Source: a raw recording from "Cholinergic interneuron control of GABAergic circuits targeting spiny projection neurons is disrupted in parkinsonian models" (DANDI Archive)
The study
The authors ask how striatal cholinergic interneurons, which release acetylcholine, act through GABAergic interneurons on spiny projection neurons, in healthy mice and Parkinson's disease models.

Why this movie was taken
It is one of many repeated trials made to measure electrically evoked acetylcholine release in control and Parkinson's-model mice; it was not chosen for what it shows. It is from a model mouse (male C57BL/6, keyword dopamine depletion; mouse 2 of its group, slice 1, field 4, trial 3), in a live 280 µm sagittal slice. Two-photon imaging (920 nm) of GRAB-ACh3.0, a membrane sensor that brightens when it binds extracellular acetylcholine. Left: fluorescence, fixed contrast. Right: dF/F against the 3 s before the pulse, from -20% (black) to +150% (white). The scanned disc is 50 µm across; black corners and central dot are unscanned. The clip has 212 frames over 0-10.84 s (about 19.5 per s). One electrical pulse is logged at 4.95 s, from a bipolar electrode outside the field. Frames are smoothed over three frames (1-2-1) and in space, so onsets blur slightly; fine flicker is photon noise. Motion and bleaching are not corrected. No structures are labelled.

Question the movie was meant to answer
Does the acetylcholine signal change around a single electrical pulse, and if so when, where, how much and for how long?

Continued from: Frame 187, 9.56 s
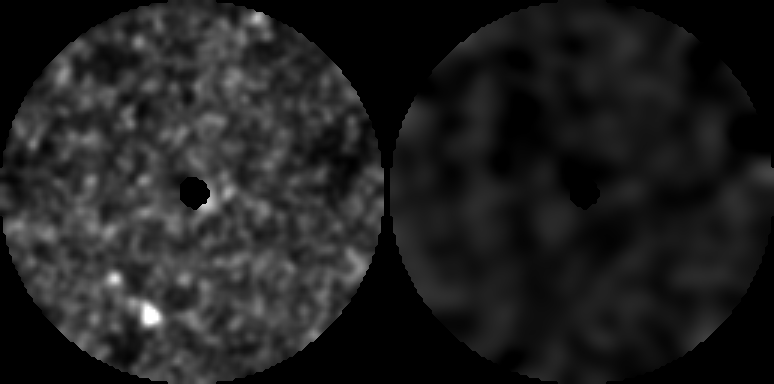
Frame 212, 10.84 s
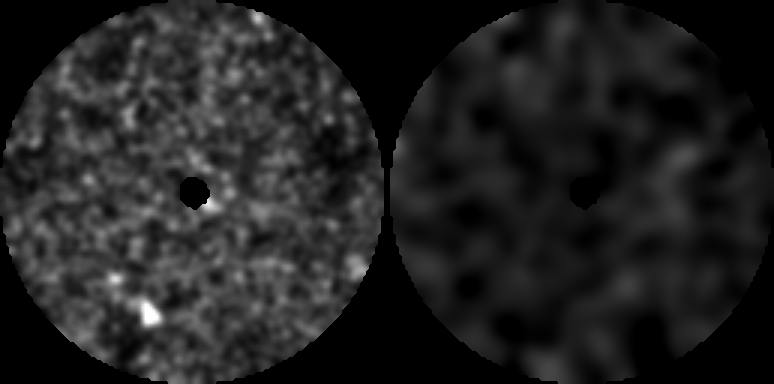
The neuropil stays at rest to the end of the recording, 5.9 s after the pulse, with no renewed acetylcholine release. GRAB-ACh3.0 dF/F levels off at about -4 to -5%, and the dips seen at 9.56 s are gone by 9.76 s. Over the whole clip the field has lost about 11-12 points, following one smooth, slowing decline that runs on either side of the response, as sensor bleaching would; it is not a late fall in acetylcholine after the pulse.

A patch between centre and rim reaches roughly 30% at 10.84 s, close to a weaker one at 10.63 s. The last frame is noisier than the others because it has no later frame to be smoothed with, so the patch is not an event. The ring near the centre is visible again at 9.97-10.17 s, as expected of a fixed profile seen through noise; its cell type remains unknown.

In this trial, then, one pulse evoked one broad release: a peak near 65% at about 0.1 s, half gone close to 0.3 s later, and back to the pre-pulse level within about 1.1 s, with perhaps a faint residue to 1.5 s. Whether dopamine depletion shaped it requires control slices.

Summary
Cholinergic interneurons supply the striatum with dense axons, and GRAB-ACh3.0 reports the acetylcholine reaching nearby membranes. Before the pulse, the neuropil showed no synchronous release, only a slow decline. At 4.88 s the centre of the field rose by about 10 points, the smoothed leading edge of the response. From 4.93 s the axons released together, probably fired directly by the pulse, though recruitment through glutamatergic fibres cannot be excluded. The dF/F averaged about 20% at 4.93 s and 50% at 4.98 s, and held a short plateau of 60-65% at 5.03-5.09 s. It halved by about 5.31 s and reached 8% at 5.65 s, an apparent decay constant near 0.3 s. This fits one volley removed by acetylcholinesterase and dilution, with sensor unbinding slowing the observed fall; in other slices, acetylcholinesterase inhibition lengthens such signals (PMC13449880). The signal was back at its pre-pulse level by about 6.1 s, with no second release through 10.84 s.

The field lost about 11-12 points of dF/F over the whole clip, from about 7% to -4 to -5%. Weakly responding tissue dimmed at least as much as strongly responding tissue, so this is probably bleaching. It limits how exactly recovery can be judged, to about 1-2%.

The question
Yes: the acetylcholine sensor signal rises around the pulse, and this trial shows it clearly. Onset, at 4.88-4.93 s, is within smoothing and scan-time error of the logged 4.95 s. The centre appears to lead the rim by about one frame, but five other fields, from control and model mice, show the same order, so scan order is the likely cause. The response covers nearly all the neuropil and is weak in sensor-poor profiles and in the brightest fixed spot. It peaks near 65%, locally 100-125%, about 0.1 s after the pulse, halves 0.28 s later and lasts about 1.1 s, with a possible faint residue to 1.5 s. The frames at 4.88-5.14 s show the rise and peak, and those at 5.19-6.06 s the decay.

Spatial origin and exact latency are only partly answered. One trial cannot show an effect of dopamine depletion: two control fields peaked near 66% and 99%, and three other model fields near 50%, 86% and 106%, so the ranges overlap.

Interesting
1. Release or sensor response has stable local differences. The map at the peak is still recognisable at 5.5-5.65 s, but not before the pulse. The patch at 5.65 s is the site that responded most strongly at the peak, near 120%. Moderate confidence in the pattern, low in its cause, since fluorescence that does not come from the sensor also changes dF/F. Test by averaging aligned trials, mapping sensor saturation with applied acetylcholine, and labelling cholinergic varicosities.

2. This field falls more slowly at first than five others: half-fall 0.28 s after the peak, against 0.16-0.20 s in two control and three other model fields. Its plateau at 5.03-5.09 s accounts for much of the difference. Release may have been prolonged or local clearance slower, or this may be trial-to-trial variation. It is not a general effect of depletion, because another field of the same mouse halved in 0.18 s. Low confidence. Test with repeated trials, glutamate and nicotinic receptor blockers, and an acetylcholinesterase inhibitor.

3. No undershoot follows the response, but a pause could be hidden. In other slices, interneurons pause for about 0.6 s even after one spike evoked by thalamic fibres (PMC12187130), which here would fall mostly beneath the decay. Moderate confidence that no dip larger than 1-2% occurs, low in what it means. Test with no-pulse trials, tetrodotoxin, a sensor-blocking muscarinic antagonist and simultaneous interneuron recording.

